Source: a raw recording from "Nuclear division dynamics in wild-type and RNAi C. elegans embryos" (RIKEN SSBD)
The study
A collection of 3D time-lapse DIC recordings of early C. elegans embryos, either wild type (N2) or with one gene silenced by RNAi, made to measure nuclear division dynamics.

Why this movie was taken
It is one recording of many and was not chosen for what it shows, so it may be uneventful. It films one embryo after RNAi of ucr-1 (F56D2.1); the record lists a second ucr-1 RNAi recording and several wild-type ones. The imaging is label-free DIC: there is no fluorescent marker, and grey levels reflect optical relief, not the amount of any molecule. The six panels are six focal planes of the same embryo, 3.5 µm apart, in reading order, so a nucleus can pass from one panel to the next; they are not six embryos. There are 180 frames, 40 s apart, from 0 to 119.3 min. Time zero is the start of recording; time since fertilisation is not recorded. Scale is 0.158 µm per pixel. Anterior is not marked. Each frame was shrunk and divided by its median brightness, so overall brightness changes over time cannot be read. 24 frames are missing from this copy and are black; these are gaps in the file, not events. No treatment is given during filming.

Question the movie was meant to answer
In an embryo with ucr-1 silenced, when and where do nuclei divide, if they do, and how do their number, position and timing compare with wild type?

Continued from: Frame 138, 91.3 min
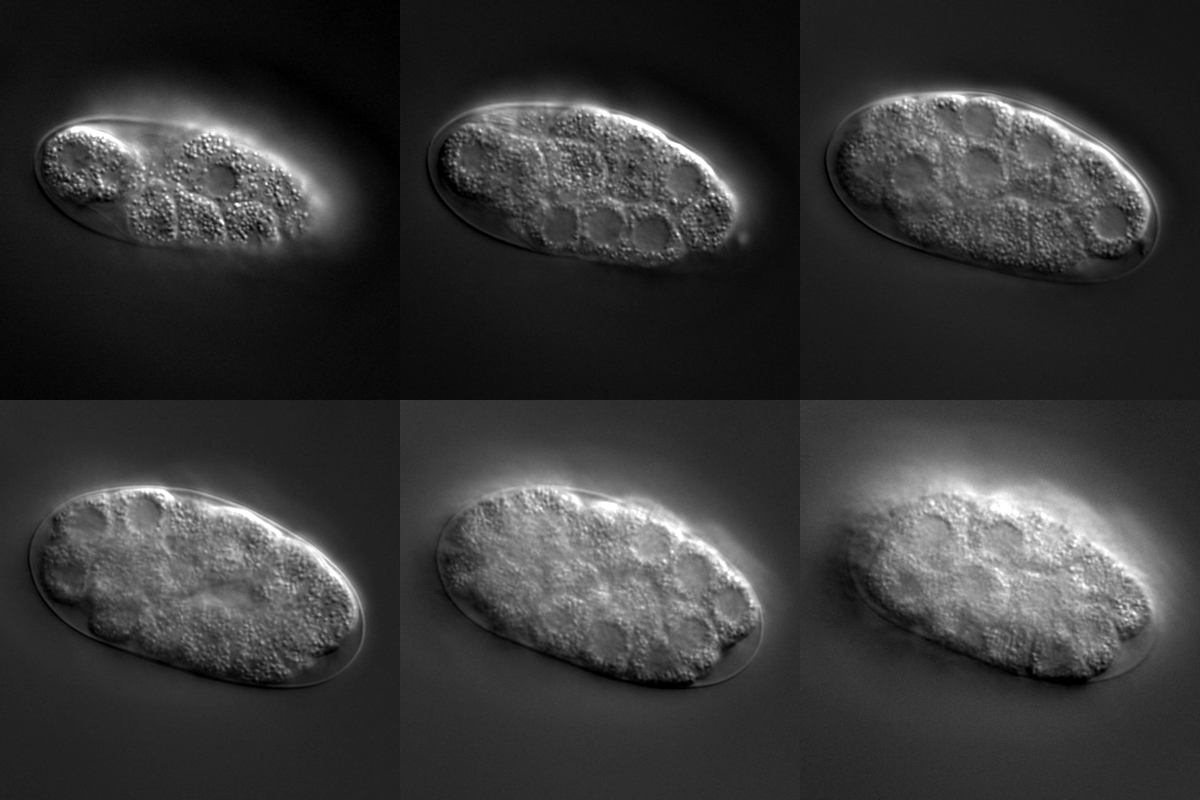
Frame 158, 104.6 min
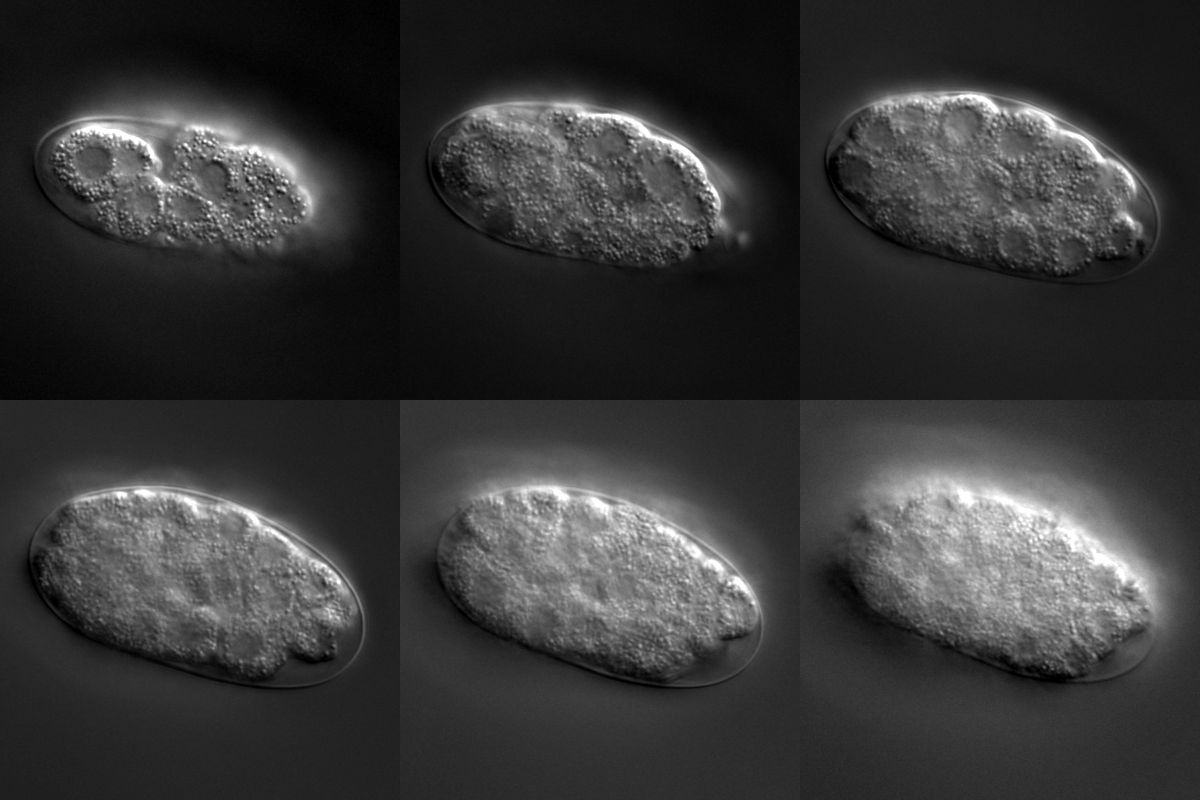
The AB lineage is passing through another mitotic wave, probably from 16 toward 32 cells, while the ventral surface closes over the sinking gut precursors. Deep AB nuclei were sharp until about 96.0 min and faded by 98.0–100.0 min. Those in the row along one flank followed by 100.0–102.6 min, consistent with envelope breakdown. Both flanks and the probable anterior end are then scalloped by clefts, and by 104.6 min small, smooth nuclei mark daughters already leaving mitosis. Deep granular cytoplasm hides many boundaries, so I cannot count completed divisions.

The internalised Ea and Ep probably enter mitosis too. Ea's nucleus blurs from 99.3 min and is gone by about 102 min; Ep's stays round longer and is lost by about 104 min, some 43–45 minutes after E's furrow. Their spindles are not resolved.

On the ventral face, the cells bordering the hollow keep interphase nuclei. Two posterior ones, probably D and the smaller P4, spread forward, narrowing the hollow to a cleft, as neighbours normally do when covering ingressed E cells.

These AB furrows come about 28 minutes after the last round, against about 24–27 in wild-type recordings of the same collection. The lengthening itself is normal; the modest slowness continues rather than worsens.

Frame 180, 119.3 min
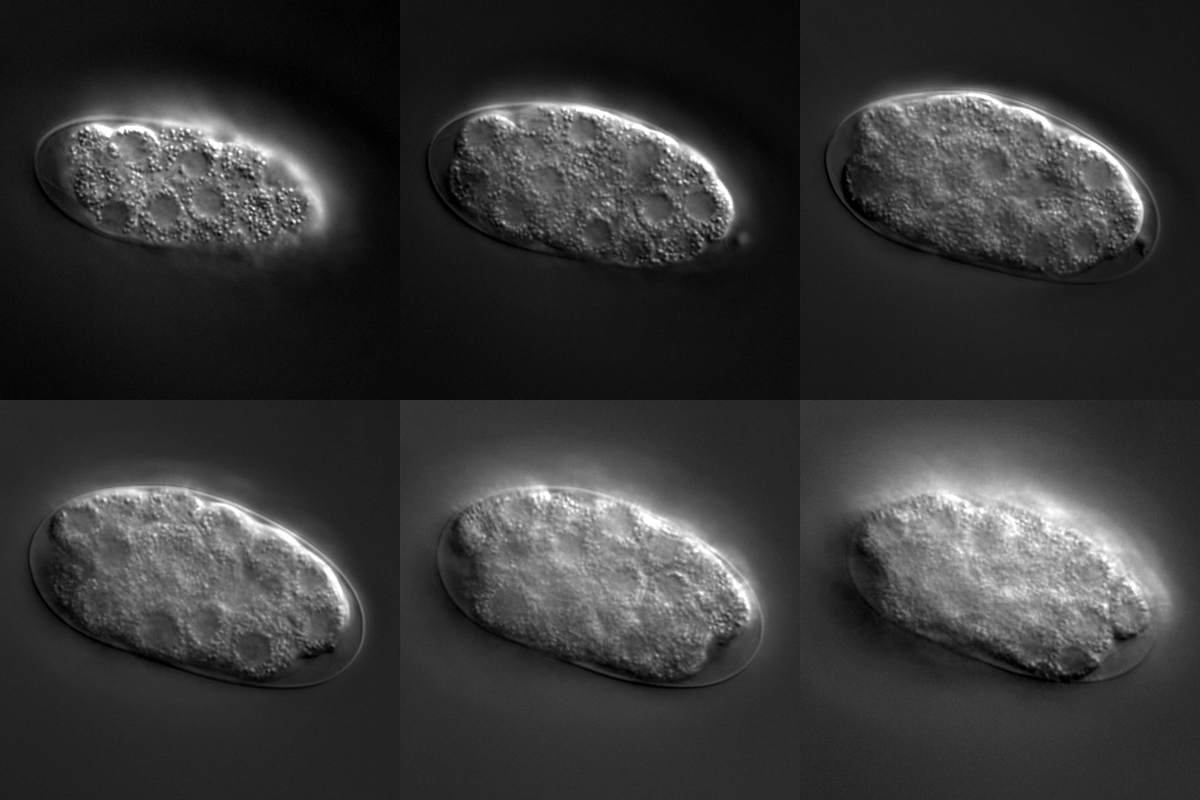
The embryo has closed its ventral surface over the probable gut precursors and returned largely to interphase. The hollow shrinks from a deep cleft at 104.6 min to a shallow notch by 109.3 min and is covered by 112.0 min. The two flank cells shift toward the midline, their nuclei remaining clear, so they contribute to closure alongside the posterior pair. In wild type, neighbours crawl and are pulled over the ingressed E cells; those forces cannot be seen here.

Small nuclei appear along the inner midline from about 107–110 min and enlarge by 115 min, near where Ea and Ep lost theirs. They are probably E daughters, though the boundaries and number are not resolved.

An anterior ventral cell, probably an MS descendant, becomes lobed and loses its clear nucleus by 109.3 min, and a nucleus appears nearby by 112.0 min, suggesting division. The larger posterior cell, probably D, keeps its nucleus until about 111.3 min; by 113.3 min the nucleus is gone and two rounded lobes stand in its place, so it is probably dividing, while its smaller neighbour stays intact.

By 119.3 min, smooth nuclei occupy several planes and most surface clefts have flattened. The recording ends without a reliable total cell count, and without visible arrest.

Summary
Unequal divisions give each lineage of the *C. elegans* embryo its own cell-cycle rate, while cell contacts within the eggshell guide packing. The zygote lost its nuclear envelope by 2.0 min, furrowed from 4.0 min and formed larger AB and smaller P1. AB furrowed at about 19.3 min and P1 at about 21.3 min, giving four cells. ABa and ABp cleaved across the long axis at about 34.7–36.0 min, EMS along it at about 38.0 min, and P2 largely through the depth at about 42–43 min. AB waves followed at about 52–53, 72–73 and 100–104 min. MS divided at about 58 min, E at about 59 min, C at about 64–65 min and P3, through the depth, at about 72 min. Nuclei re-formed and enlarged as cells flattened between divisions. From about 78–81 min the probable gut precursors sank from the ventral face; neighbours covered them by 112.0 min. Their nuclei disappeared at about 102–104 min, probably in mitosis. Cortical forces, checkpoints and signalling are inferred from other work.

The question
Largely answered. Nuclei divide repeatedly: one nuclear region becomes four nuclei, then seven, 15 and about 24 cells, then many nuclei. Order and position resemble wild type: AB before P1, AB daughters before EMS, then P2, and later AB, MS, E, C, P3. ucr-1 RNAi causes no visible arrest or early polarity defect here. Timing is modestly slow. From AB's furrow to the 16-to-32-cell AB wave takes about 81 min here and 82 min in the second ucr-1 embryo, against 69–76 min in four wild-type recordings, about 14% longer, with the excess spread over successive cycles. The recordings appear to come from different dates with temperature unrecorded, so the slowing cannot yet be assigned to the RNAi. The later wave times in the comparison embryos come from bursts of shape change, not from counted cells. Counts here after about 24 cells are estimates.

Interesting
1. Both ucr-1 embryos run slow from the first cycles on, and their last AB step (28 and 29 min) lengthens by about the same factor, 1.4, as in wild type (about 1.4–1.6). A globally slower clock therefore fits better than a late failure. Reduced ATP could do this, but so could a culture about 1.3 °C cooler, taking a Q10 near 2.8 [PMC12394406]. I am fairly confident of the slowing, not its cause. Paired ucr-1 and control embryos on one slide, with an ATP sensor, would separate these.

2. The probable Ea and Ep begin to sink about 20 minutes after birth and are about 7 µm deeper by 91 min, while their nuclei stay intact until about 102–104 min. This fits an extended G2 [PMC9641140] that permits apical constriction, whose contractile flows rise about 18 minutes after Ea and Ep are born in wild type [PMC3583717]. Sinking is fairly certain; the identities, and the later division inside, are less so. An *end-3* lineage reporter with labelled myosin, and forced early E division, would test it.

3. The cell mass repeatedly withdraws from and refills the anterior eggshell space: it is wide at 0.0 min, nearly filled at 27.3 min and open again at 42.0 min. Mitotic tension, adhesion and packing may drive this. The change is clear; the cause is a guess. Membrane and myosin imaging with mild contractility or cadherin knockdown could test it.

